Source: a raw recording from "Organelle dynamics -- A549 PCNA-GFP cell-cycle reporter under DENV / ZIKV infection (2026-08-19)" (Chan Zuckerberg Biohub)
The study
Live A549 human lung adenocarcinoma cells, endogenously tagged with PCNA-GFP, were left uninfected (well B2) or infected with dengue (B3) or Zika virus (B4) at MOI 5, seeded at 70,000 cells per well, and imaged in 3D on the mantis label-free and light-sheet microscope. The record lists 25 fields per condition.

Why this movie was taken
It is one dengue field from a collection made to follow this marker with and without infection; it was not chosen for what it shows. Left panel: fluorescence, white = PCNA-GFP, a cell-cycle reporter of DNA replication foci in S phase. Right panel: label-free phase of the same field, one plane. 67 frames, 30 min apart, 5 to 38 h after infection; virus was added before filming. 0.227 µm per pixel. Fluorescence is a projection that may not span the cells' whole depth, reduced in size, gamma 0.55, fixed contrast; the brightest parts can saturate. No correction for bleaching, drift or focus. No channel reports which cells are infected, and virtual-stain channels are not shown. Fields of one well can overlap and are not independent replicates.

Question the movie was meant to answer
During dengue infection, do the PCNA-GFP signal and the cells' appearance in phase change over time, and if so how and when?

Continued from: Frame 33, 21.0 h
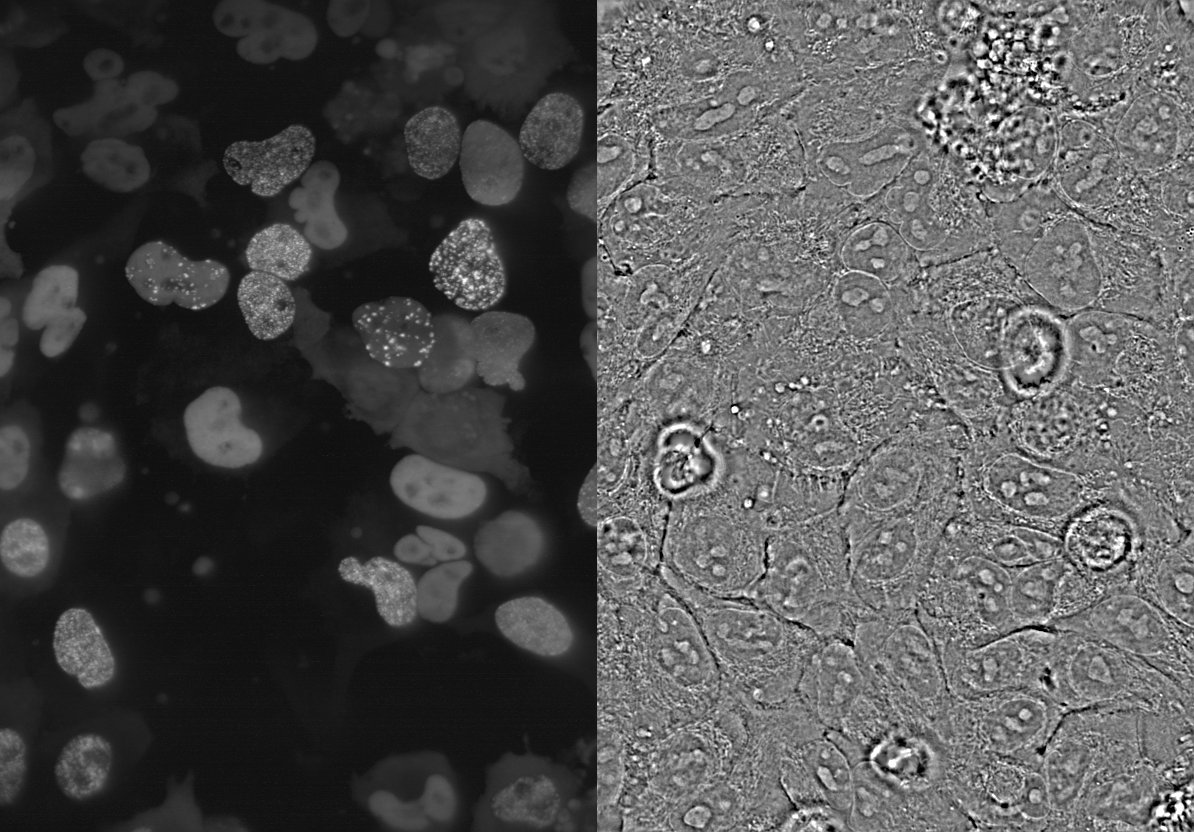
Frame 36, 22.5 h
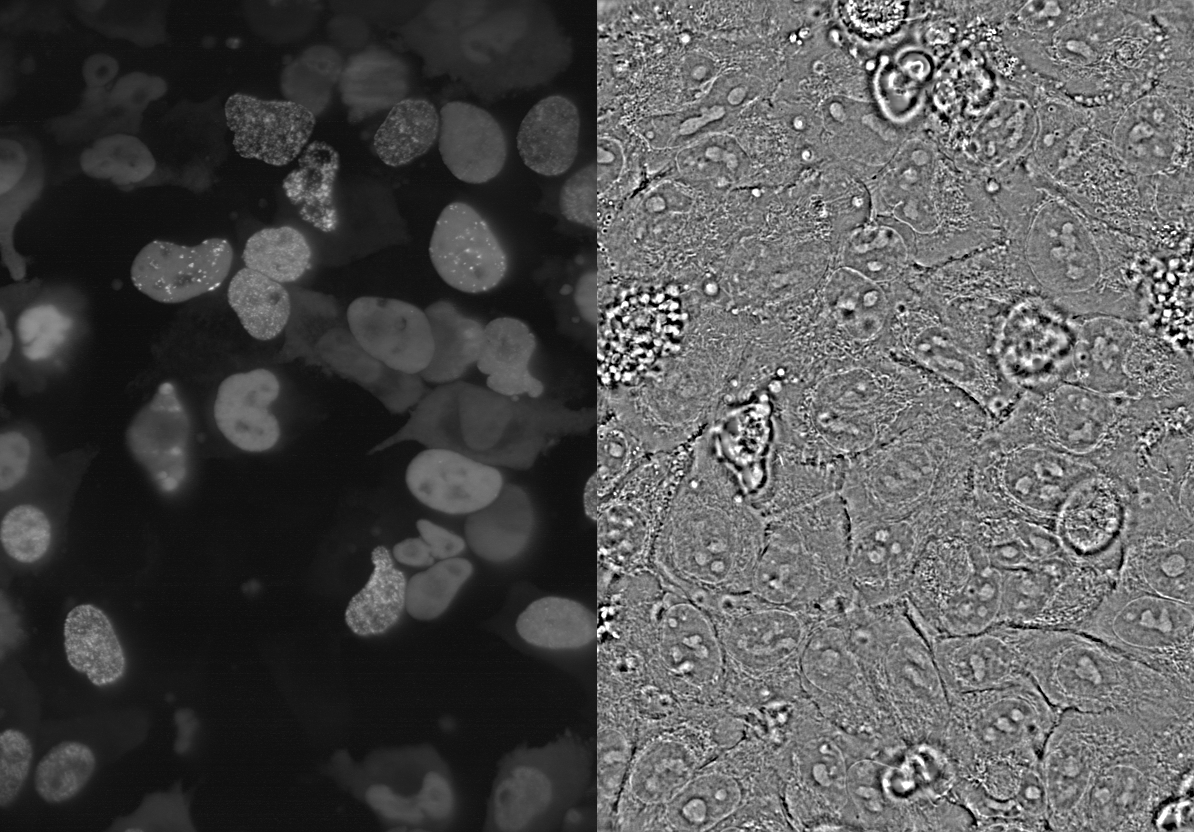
Death is still recruiting new cells while neighbours finish S phase. The bilobed nucleus at the left margin is intact and smooth at 22.0 h, then condenses into a bright, blurred mass beneath vigorous blebbing by 22.5 h. It is probably the one that lost its foci near 17.5 h, so it likely died in G2 without dividing. A cell at the right edge blebs at the same time. The cause, dengue or otherwise, is still open.

The coarse nucleus right of centre loses its last foci by 21.5 h. The upper-right nucleus holds large foci until 22.0 h, then keeps only a few in a bright nucleoplasm, consistent with PCNA unloading as replication ends. The central-left nucleus still retains late foci.

The lobed upper-central nucleus switches from smooth to coarse, gapped foci within 30 min. That could be S entry, but early S foci are usually finer, so stress or early death is possible.

The retracted right-hand cell remains round and undivided, which makes normal mitosis less likely.

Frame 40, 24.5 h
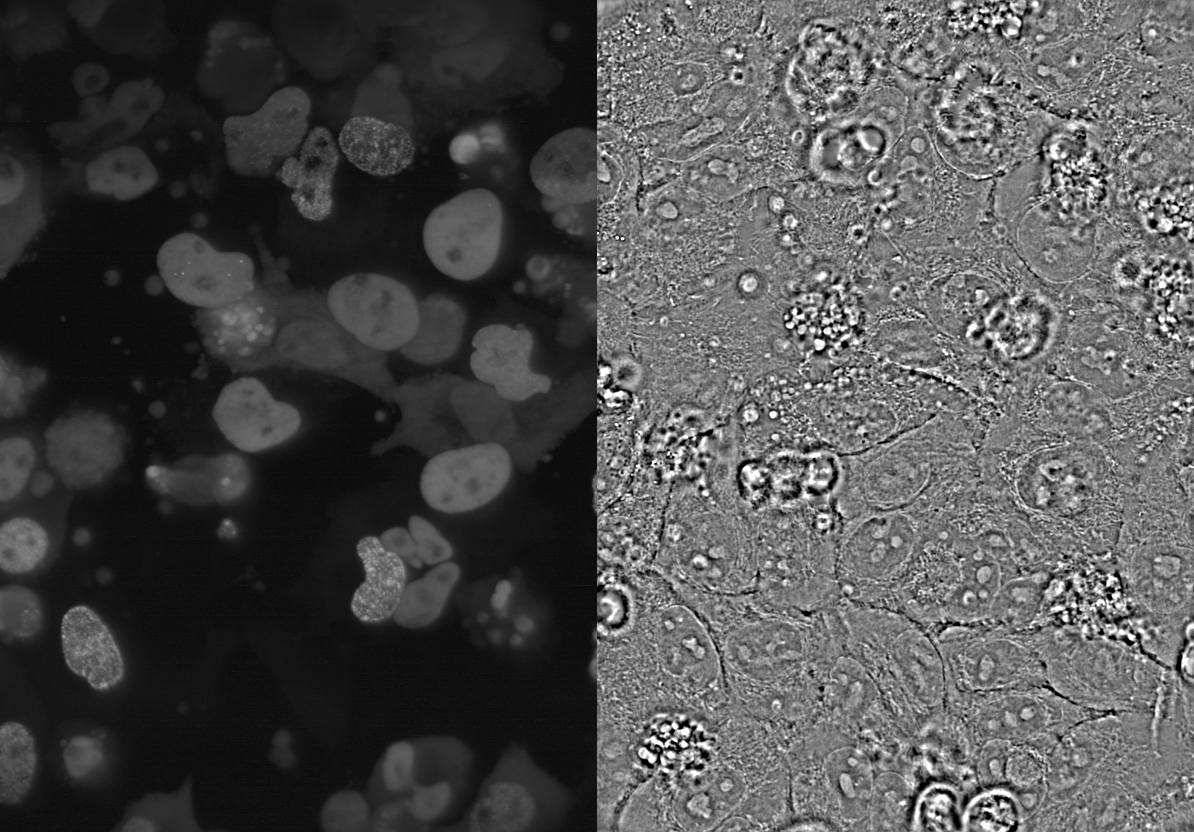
Death is accelerating, taking cells with and without replication foci, while survivors still finish S phase. The paired central nuclei lose most of their foci by 23.0 h, condense together by 23.5 h and break into many PCNA-containing bodies by 24.0 h within one blebbing mass. This is probably apoptosis of a single binucleate cell, so I should not have favoured separate sisters. An S-phase cell at lower left shrinks and blebs by 23.5 h, and a smooth upper-right nucleus condenses then too. The smooth lower-right nucleus becomes small and patchy at 24.0 h and fragments by 24.5 h, so texture can precede death rather than mark S entry.

The lobed upper-central nucleus, however, keeps its coarse pattern without collapsing. The central-left nucleus goes from large foci to a few dots, and the bright right-hand one becomes smooth, both consistent with replication ending. No labelled nucleus clearly divides. The timing fits progressive dengue damage, but without controls or infection labels that remains a guess.

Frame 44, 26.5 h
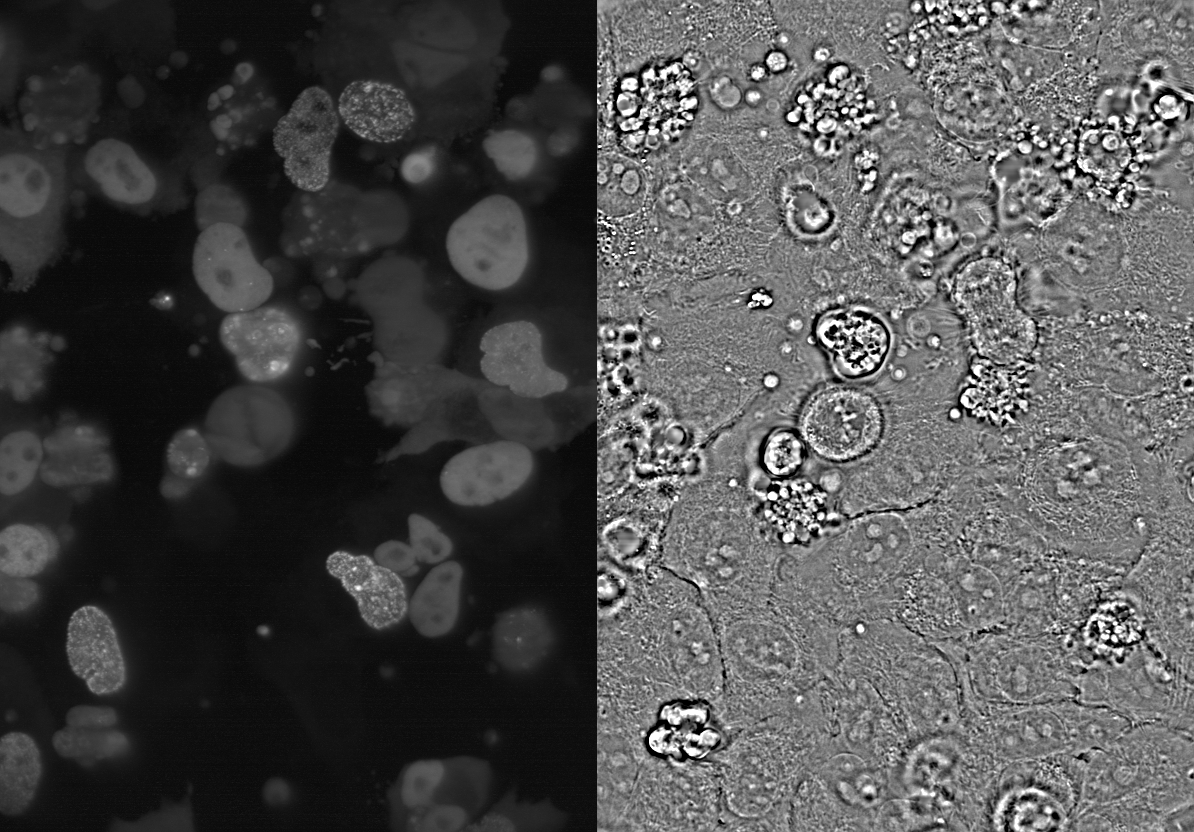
Surviving cells can still enter mitosis at 26.5 h, so the growing death has not closed the G2/M transition. Two smooth central nuclei, probably in G2, go through it. The right one disperses PCNA through the cell by 26.0 h, and the cell pinches into a dumbbell by 26.5 h, consistent with division. The left one becomes round and mottled at 26.0 h, probably prophase, then forms a round cell with a PCNA-poor band, as expected at metaphase.

Death continues beside them. A finely textured upper nucleus dims at 25.0 h and fragments by 25.5 h. A dim, spread central cell retracts and blebs at 26.0 h, leaving PCNA-containing membrane threads. The upper-right nucleus gains fine texture at 26.0 h and collapses by 26.5 h.

The lobed upper-central nucleus survives with finer, more even foci, favouring S phase over the stress I considered. Its oval neighbour coarsens, consistent with advancing replication. Infection could differ between dying and dividing cells, but nothing here tests that.

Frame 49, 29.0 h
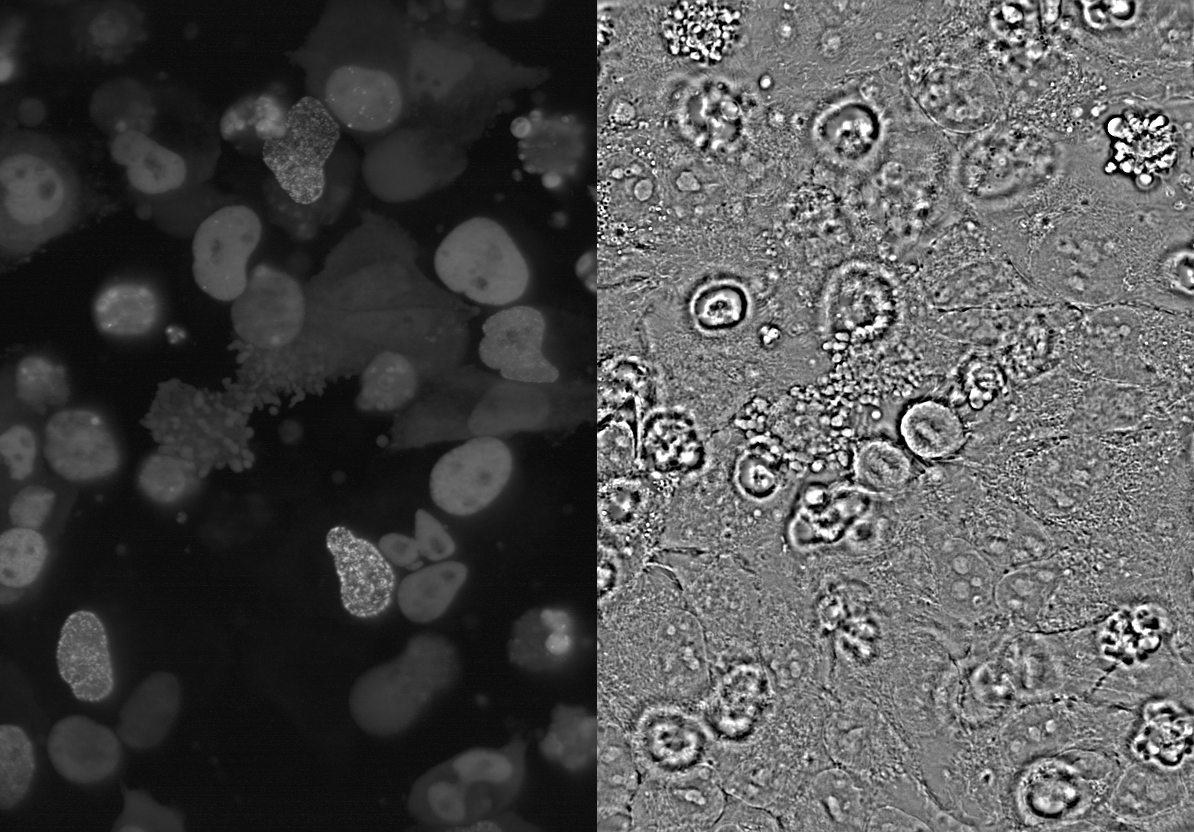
Cells can still pass through mitosis, but not all of the resulting daughters recover. The metaphase cell divides by 27.0 h, confirming the earlier reading, yet both daughters stay covered in blebs through 29.0 h, with dim PCNA and no clear PCNA-filled nucleus. Early-movie daughters respread sooner, so these are probably dying or failing to complete mitotic exit. The dumbbell cell also divides: by 27.5 h a boundary separates two flat daughters, and by 28.0 h one of them has a faint nucleus, so it has begun to rebuild its envelope and reimport PCNA.

Fluorescence again undercounts division. In phase, at least two cells with little or no PCNA-GFP round up on retraction fibres and split in the lower left and centre, one between 27.5 and 28.0 h and one between 28.5 and 29.0 h.

S phase still finishes in at least one cell. The oval upper nucleus gathers PCNA into large foci by 28.5 h, then is almost smooth at 29.0 h. Its lobed neighbour keeps fine foci.

The mottled, condensed central cell becomes rounder and dimmer from 28.5 h, probably swelling and leaking PCNA in secondary necrosis. Another bright, rounded cell shifts inward from the left, probably detached. The link to dengue remains unproven.

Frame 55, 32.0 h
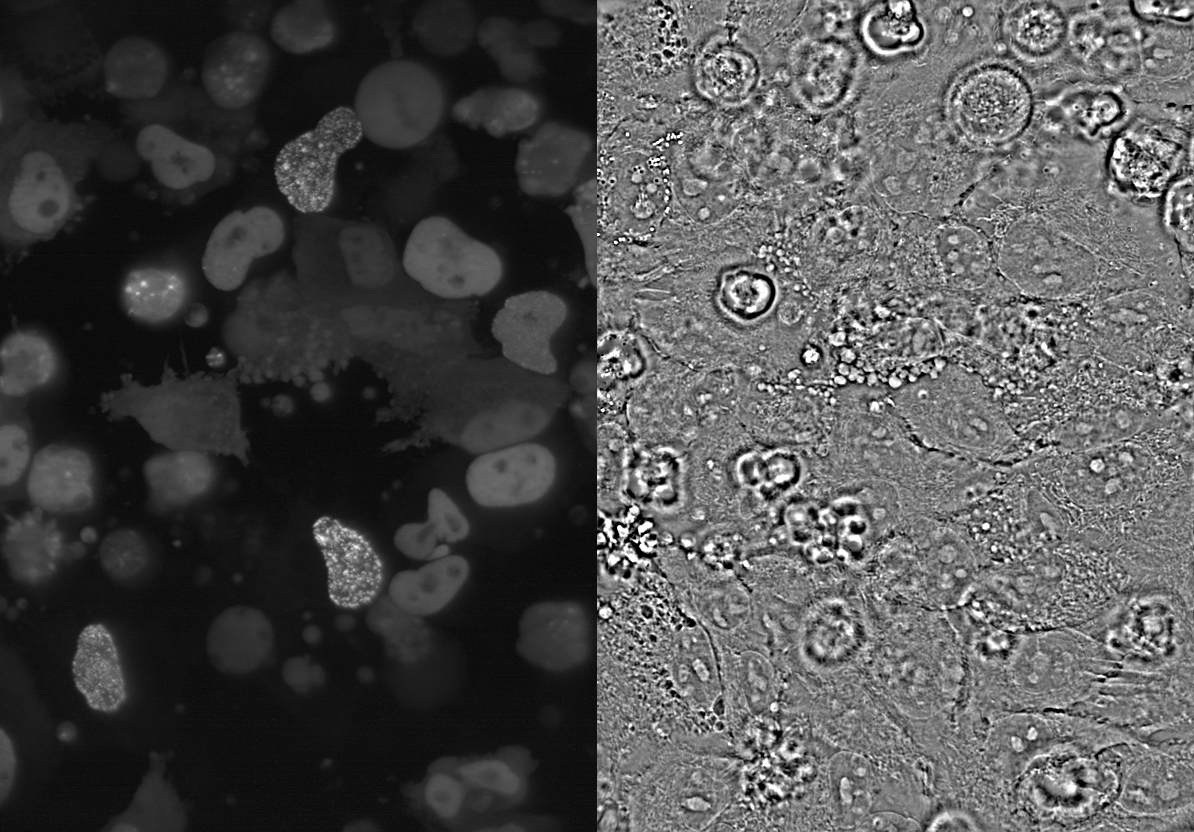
Mitosis remains accessible at 32 h, while recovery after it now looks better than I judged. The oval upper nucleus that finished S phase near 29 h stays largely smooth to 31.5 h, then its PCNA disperses through a rounded cell with a PCNA-poor band by 32.0 h, as expected at metaphase. It spent about 3 h in G2.

The left blebbed daughter flattens and loses most of its blebs from 30.0 h, so my suspicion that it was dying was probably premature; it still shows no clear PCNA-filled nucleus. Under the right one, phase shows a nuclear outline that PCNA does not fill, although an overlapped unlabelled cell could explain it. The dumbbell cell's daughters keep recovering: one has a distinct nucleus with nucleoli by 29.5 to 31.0 h, and the other's nucleus fills with PCNA more slowly, becoming clear by 32.0 h.

Near the left margin, a finely textured nucleus, probably in S phase, condenses into bright pieces by 30.5 h and becomes a spiky remnant. The lobed, central and lower-left S-phase nuclei keep their foci, so replication persists. A flat lower-left cell with little PCNA-GFP fills with dark-centred vacuoles between 31.0 and 32.0 h while its nucleus stays intact, so this is a real cytoplasmic change and not just focus; its cause is unknown.

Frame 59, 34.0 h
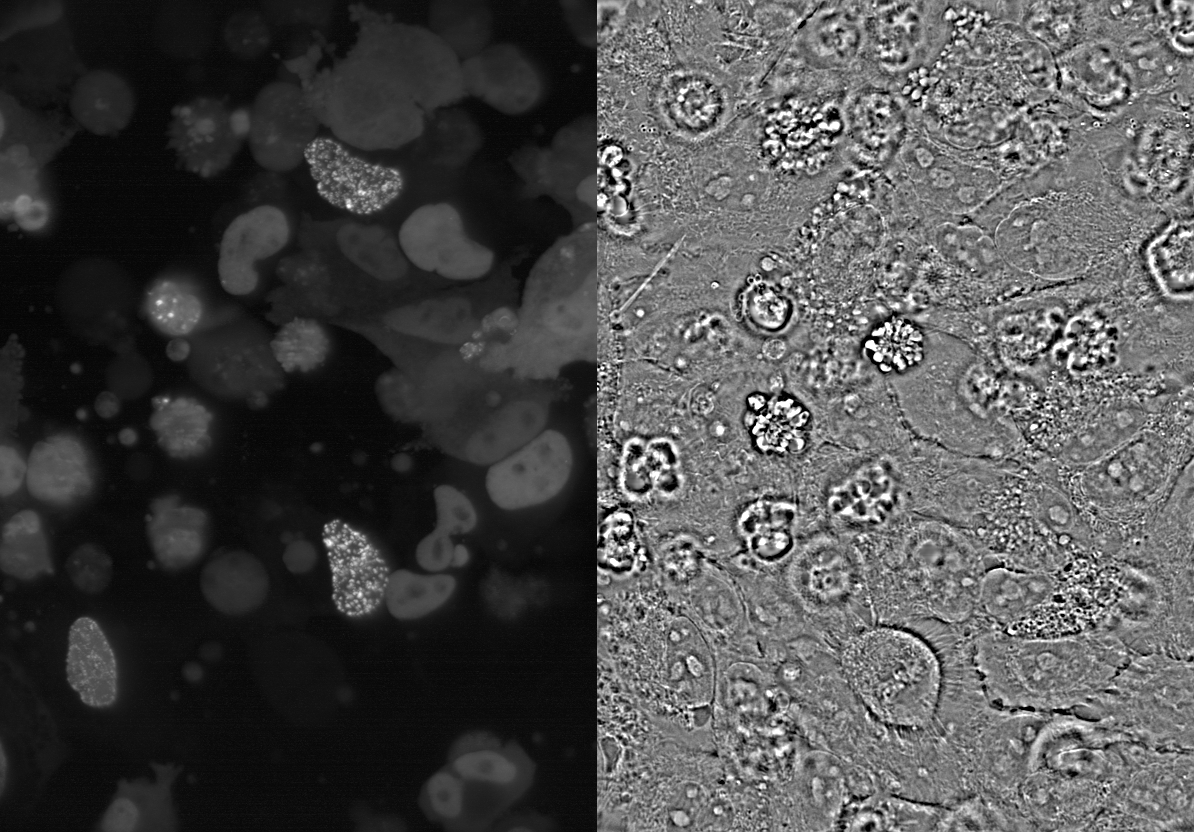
Cell death now takes cells in several states, yet division has not stopped. On the right, a finely grained nucleus condenses and brightens by 32.5 h, shrinks by 33.0 h and breaks into PCNA-containing bodies, a sequence typical of apoptosis. The smooth upper-left nucleus follows by 33.0 to 33.5 h, and one at the left margin also fragments.

Two dim, spread cells retract into compact, blebbed bodies, the left one from 32.5 h and the central one by 33.5 h. They are probably the blebbed daughters, so recovery was only temporary and my change of mind at 32 h was wrong.

The rounded upper cell, in contrast, divides: it is a pair of blebbing daughters by 32.5 h, and by 33.5 h they have respread side by side, with nuclear outlines in phase although their PCNA is still largely cytoplasmic.

Replication continues in three bright S-phase nuclei. Foci in the lobed and central ones coarsen, suggesting later S. A nearly unlabelled lower-central cell retracts at 34.0 h, leaving fibres; this may be mitotic rounding. The vacuoles of the lower-left cell peak near 32.5 to 33.0 h and are much smaller by 34.0 h, so that change is reversible and not a step into death here. Dengue's role remains untested.

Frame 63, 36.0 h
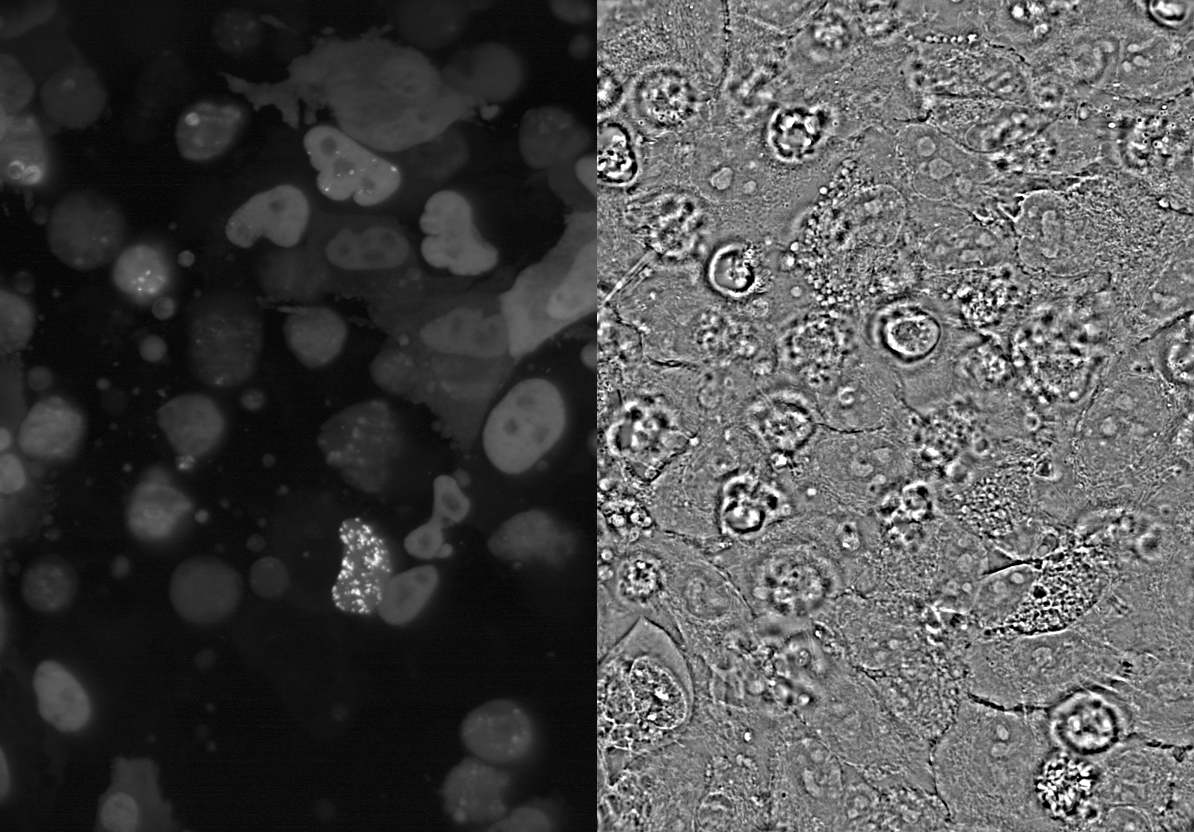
Replication is finishing in the surviving cells while death continues. The lobed upper-central nucleus coarsens its foci through 35.5 h, then is smooth except for a few spots at 36.0 h, as PCNA unloads. It first showed foci near 22.5 h, so its S phase lasted about 13.5 h, no longer than the 16 h or so taken by two nuclei that loaded PCNA at 5.5 to 7 h; this cell gives no sign of slowed replication. The other central nucleus keeps fewer, larger foci, typical of late S. The lower-left nucleus is smooth by 34.5 h, about 22 h after its first foci and with no coarse stage seen, and its cell later draws in, so an ordinary exit from S phase is uncertain.

The nearly unlabelled lower-central cell was mitotic: it splits by 34.5 h and its products flatten by 35.0 h. At the lower right, cells with distinct nuclei round up, disperse their PCNA and in part bleb by 35.0 h, probably dying. Nearby, a flat cell with an intact nucleus becomes packed with small vacuoles.

The two blebbed bodies become smoother by 36.0 h without respreading or rebuilding nuclei. Blebbing has probably run down after death, although recovery is not excluded. The right-hand smooth nucleus becomes deeply lobed, possibly from stress.

